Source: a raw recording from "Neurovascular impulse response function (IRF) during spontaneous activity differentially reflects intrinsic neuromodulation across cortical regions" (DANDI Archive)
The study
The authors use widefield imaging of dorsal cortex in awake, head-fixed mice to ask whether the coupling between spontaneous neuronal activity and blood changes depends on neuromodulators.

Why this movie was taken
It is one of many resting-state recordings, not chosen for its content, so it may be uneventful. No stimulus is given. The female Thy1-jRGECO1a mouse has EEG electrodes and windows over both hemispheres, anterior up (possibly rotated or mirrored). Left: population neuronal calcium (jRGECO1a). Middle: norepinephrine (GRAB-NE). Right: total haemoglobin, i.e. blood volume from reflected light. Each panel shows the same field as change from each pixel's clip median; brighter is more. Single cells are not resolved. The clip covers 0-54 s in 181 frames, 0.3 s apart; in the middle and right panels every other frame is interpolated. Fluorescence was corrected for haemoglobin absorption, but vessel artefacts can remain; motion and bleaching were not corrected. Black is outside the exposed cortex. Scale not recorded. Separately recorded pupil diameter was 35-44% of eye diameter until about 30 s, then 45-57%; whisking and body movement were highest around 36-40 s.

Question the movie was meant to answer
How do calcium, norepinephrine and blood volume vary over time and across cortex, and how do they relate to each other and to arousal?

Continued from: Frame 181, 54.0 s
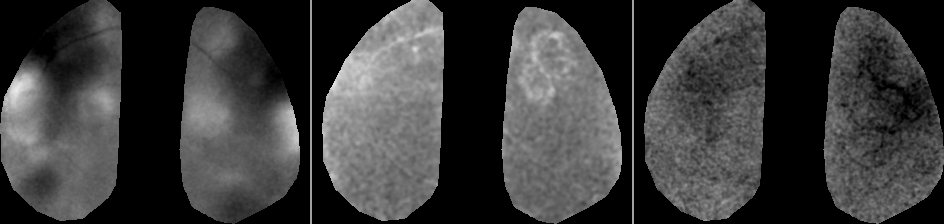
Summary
Excitatory cortical neurons set local demand for blood, arterioles adjust blood volume, and the brainstem locus coeruleus probably acts on both through widespread norepinephrine release. Until about 29 s the pupil was small. Neuronal calcium alternated between regional activity and silence, often on both sides, with pauses and rebounds at 0.6-0.9 and 15.0-15.3 s, a medial surge at 13.5 s and shared silence at 27.3 s. The medial surge was followed 0.9 s later by dilation of the vessels above it. GRAB-NE mostly swung modestly, but one clear rise peaked at 13.2 s as blood volume fell.

From 29.4 s, as the pupil widened, GRAB-NE rose in five larger pulses: near 31.2, 33.9-36.0, 39.0, 41.4-42.0 and 53.4 s. Blood volume fell broadly with each and surface branches emptied, consistent with noradrenergic constriction. Vessels refilled as GRAB-NE fell, most conspicuously in a medial arteriole tree at 39.9-40.2 s, just after a strong calcium surge. Neurons kept alternating throughout. At 54.0 s GRAB-NE was fading while lateral branches remained empty.

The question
The movie answers much of it, as correlation. Calcium varied fastest and most regionally, GRAB-NE was broader with an anterolateral emphasis, and blood volume combined both patterns. Once the cortex-wide average is removed, local blood volume follows local calcium by about 0.9 s, equally well before and after 29 s (mean correlation 0.44 and 0.45). The cortex-wide part instead opposes GRAB-NE, more strongly after 29 s (-0.72) than before (-0.44), so in this clip arousal strengthens the global opposition without visibly weakening local coupling.

That opposition has no resolvable lag at 0.6 s sampling, and blood sometimes turned first (30.6 and 52.8 s), so norepinephrine is not shown to cause it. Haemoglobin leakage is visible along vessels, and in other work vasoconstriction at movement onset mimics sensor signals (PMC12119086). In a mutant-sensor control mouse the opposition was much weaker (-0.26, about a tenth of the slope), so leakage is unlikely to be the whole explanation. GRAB-NE followed whisking by about 2 s (correlation 0.88) and pupil size less well (0.5). Noradrenergic axons do fire with whisker movement (PMC10238096), but the mutant sensor also rose somewhat after whisking, and another clip of this mouse showed a weaker link.

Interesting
1. Slow, often bilateral calcium alternation persisted with a wide pupil (35.4, 41.4, 54.0 s). Arousal may reshape synchrony without abolishing it. I am fairly confident of the persistence, less of its meaning. Compare interhemispheric coherence and EEG slow power across many pupil-defined epochs.

2. GRAB-NE usually rose most in anterolateral cortex of one hemisphere (31.2, 42.0, 53.4 s), yet blood loss was deeper in the partner. That partner's blood volume swung about 1.5 times as much overall, refills included, so a general difference in vessel reactivity or optics is likelier than greater sensitivity to norepinephrine. Measure arteriole diameter on both sides by two-photon imaging, with and without unilateral adrenergic blockade.

3. Ring-like anterior patches repeatedly amplified the sensor's rises and falls in one place. A closely matching patch appears in another recording of this mouse, and similar rings occur in another mouse, so a fixed feature such as uneven expression, tissue or window structure is much likelier than local release. Check raw baseline fluorescence and histology.

